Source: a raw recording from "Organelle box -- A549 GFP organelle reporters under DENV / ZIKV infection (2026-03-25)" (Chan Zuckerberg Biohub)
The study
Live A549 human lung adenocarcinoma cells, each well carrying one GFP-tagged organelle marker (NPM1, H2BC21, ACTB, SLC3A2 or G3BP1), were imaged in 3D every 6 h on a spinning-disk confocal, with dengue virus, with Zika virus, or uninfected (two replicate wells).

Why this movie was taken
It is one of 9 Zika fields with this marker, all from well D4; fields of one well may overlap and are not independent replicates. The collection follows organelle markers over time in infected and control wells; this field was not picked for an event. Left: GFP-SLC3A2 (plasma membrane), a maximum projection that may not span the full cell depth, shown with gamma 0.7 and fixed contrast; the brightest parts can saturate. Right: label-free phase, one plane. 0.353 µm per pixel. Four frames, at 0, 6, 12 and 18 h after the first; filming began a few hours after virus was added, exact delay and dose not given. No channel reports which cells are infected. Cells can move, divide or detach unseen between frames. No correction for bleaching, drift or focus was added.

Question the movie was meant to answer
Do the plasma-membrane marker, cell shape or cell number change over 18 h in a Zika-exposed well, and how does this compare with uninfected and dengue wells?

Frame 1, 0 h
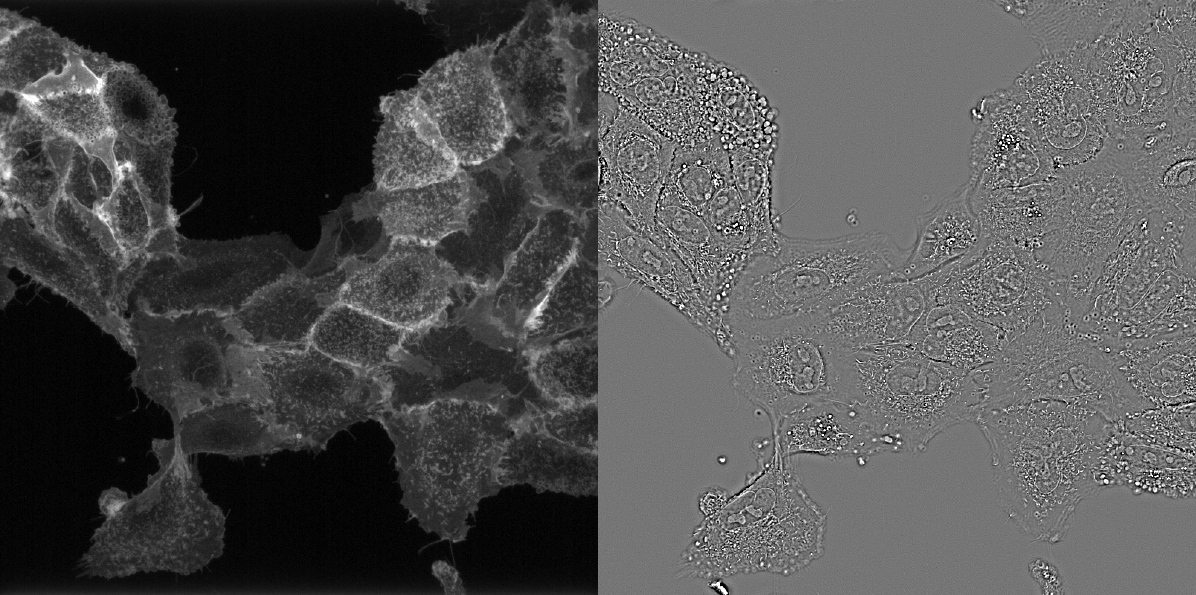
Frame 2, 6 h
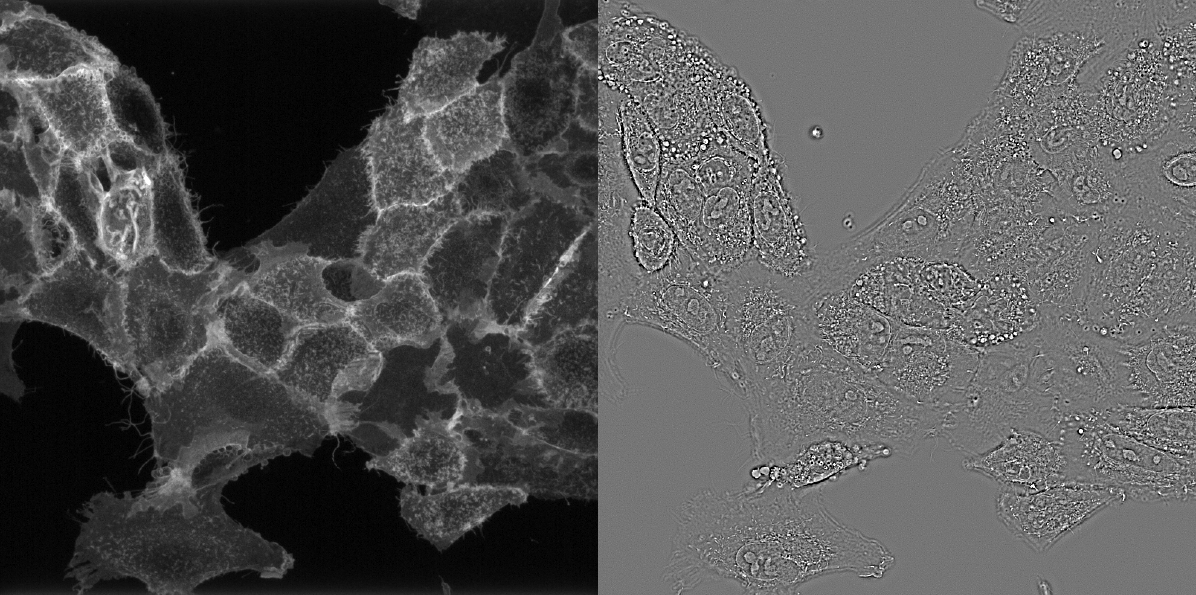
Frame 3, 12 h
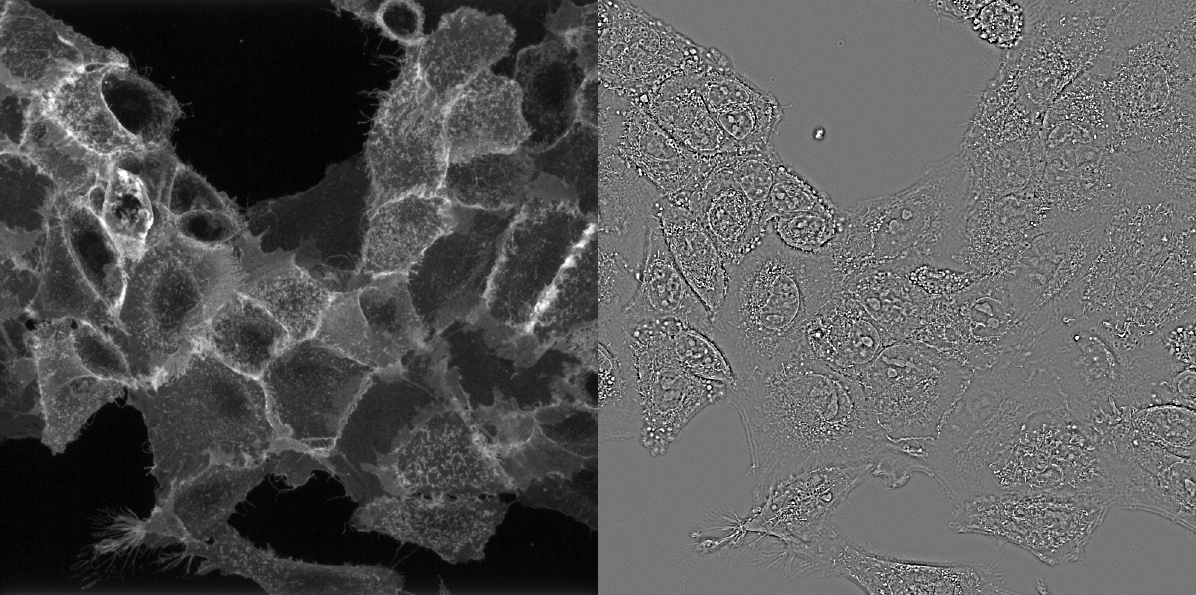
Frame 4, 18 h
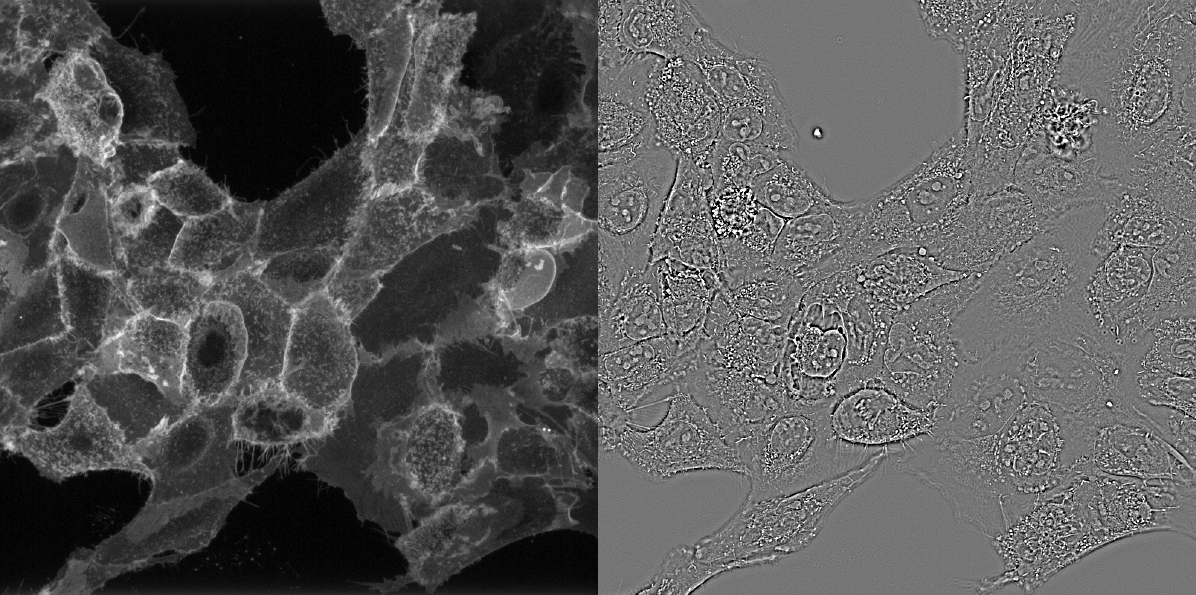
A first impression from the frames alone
A polygonal sheet cell becomes a raised, sharp-edged oval with a nucleus and folded clear spaces. A polygonal cell with a dark, speck-poor centre sits at nearly the same place at 6 and 12 h. At 18 h that place holds an oval with a sharp SLC3A2 outline, and phase shows curved folds and clear spaces around a nucleus that keeps its nucleoli. It is therefore not in mid-mitosis. Candidates are a vacuolated cell, early rounding before mitosis, a cell climbing onto neighbours, and cell-in-cell enclosure (entosis), which would leave curved membranes and a space around an inner cell. Zika-linked vacuolation is possible but has no direct support here.

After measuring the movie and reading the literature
Big clear cavities surround nuclei in Zika-exposed cells
By the last time point one cell in a Zika-exposed well shows large clear spaces around its nucleus, and about ten similar cells appear in two other fields of that well but no clear case in three dengue or uninfected fields, which fits (without proving) the vacuole damage already known for Zika virus.

What could not be settled comes first. Whether the inner body has its own surface membrane is undecided. My first ring test found almost no SLC3A2 peak at the inner phase edge (8% of rays). With controls, the same kind of test gave 29% for this cell, 19-38% for five real cell boundaries and 8-18% for three nuclear edges. It therefore does not exclude a cell inside a cell, or a contracted cell. Orthogonal views and ER, lysosome or viral labels are not available.

What is seen is sound. At 18 h an oval with a sharp SLC3A2 outline stands close to where a dark-centred polygonal cell was at 6 and 12 h. Phase shows a nucleus with nucleoli, granular cytoplasm and smooth surrounding spaces divided by thin septa. Identity across the 6 h gap is inferred, and 'raised' is untested.

The strongest support for vacuoles comes from other cells. In a second Zika field, cells ordinary at 12 h have cavities at 18 h: a lobed nucleus bulges into a clear space, and a flat cell holds a honeycomb of chambers beneath an unbroken SLC3A2 sheet. The honeycomb septa carry little SLC3A2 (3 of 18 lines raised, against 3 of 5, 5 of 8 and 4 of 11 in border regions). By eye, about 11 such cells occur in 3 of 3 Zika fields (1, 4, 6), against none clear and one borderline in three non-Zika fields. The count was unblinded, has no denominator, and comes from one Zika well.

Line density at 18 h is 29-41 per thousand pixels in Zika fields against 14-18 in the others. This is weak support: it counts borders, one uninfected field reached 26 at 0 h, and the SLC3A2 content of these lines does not differ between wells. The strict compartment detector missed the named cell and scored four in the dengue field.

Could the image processing make this? The GFP is a projection and may lose an upper or inner membrane, so it limits the membrane test and can create dark centres. Phase is one reconstructed plane whose contrast grows in all movies; filtering can sharpen edges or add dark fringes, but would not by itself make honeycomb chambers in some cells and not their neighbours.

The best reading is late vacuolation, probably Zika-linked; cause and ER origin are untested. Nearest opened study: Zika-infected myoblasts with vacuolization and nuclear alterations (PMC7508361); a review describes ER-derived vacuoles and paraptosis-like death. Left as new are the cell line, the label-free view beside a surface marker and the 12-18 h timing: a modest new case of a known kind.

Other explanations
Entosis / cell-in-cell: about 15% for the named oval. For: a rounded body within a gap; ring test compatible with an inner membrane. Against: no second nucleus or displaced host crescent recognised; honeycomb chambers in similar cells do not look like it.
Contracting cell with gaps and retraction fibres to neighbours: about 15% for the oval. For: the neighbour below has retraction fibres; the edge test fits a cell boundary. Against: spaces lie within the SLC3A2 rim.
Mitotic rounding: under 3%; nucleoli and nuclear edge persist, and mitotic cells elsewhere look different.
Non-viral vacuolation (osmotic, crowding, light, macropinosomes, endolysosomes) or a well effect: not excluded. The one DENV field of similar crowding argues against crowding alone.

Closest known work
Nearest opened: PMC7508361, Zika-infected human myoblasts with strong vacuolization and nuclear alterations by electron microscopy at 48 h. Same: vacuolated Zika-exposed human cells. Differs: cell type, time, method; infection verified there, not here.
PMC6971992 (opened), review: describes time-lapse and electron microscopy of extensive ER-derived vacuoles before paraptosis-like death (Monel 2017).
Monel et al. 2017, PMC5470047: tried, not in the open collection; known here only through citing papers.
PMC9555206 (opened): vacuoles in Zika-infected neural progenitors, more by 72 h; says Monel used HeLa, fibroblasts and astrocytes.
PMC9655878 (opened): plasma-membrane-derived vacuole-like dilations in A549 after tonicity change; a non-viral route in this cell line.
PMC12713146 (opened): live autophagy imaging in Zika-infected cells; the searched passages report no vacuoles.
PMC7697661 (abstract only): vacuoles in Zika-infected neural progenitors.
Left as new: A549 cells, label-free phase beside a surface marker, and appearance between 12 and 18 h of filming.

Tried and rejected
Radial inner-ring test: looked negative (8%), but with positive and negative controls it does not discriminate; withdrawn as evidence against entosis. Closed-compartment detector: missed the named cell. Field-wide GFP ratio on phase lines: no difference between wells. Whole-panel phase registration: inconsistent shifts up to 41 px, GFP used instead. Phase sharpness: rises in all movies. Searches on entosis with infection in A549 and on Zika nuclear lobing: no direct match.

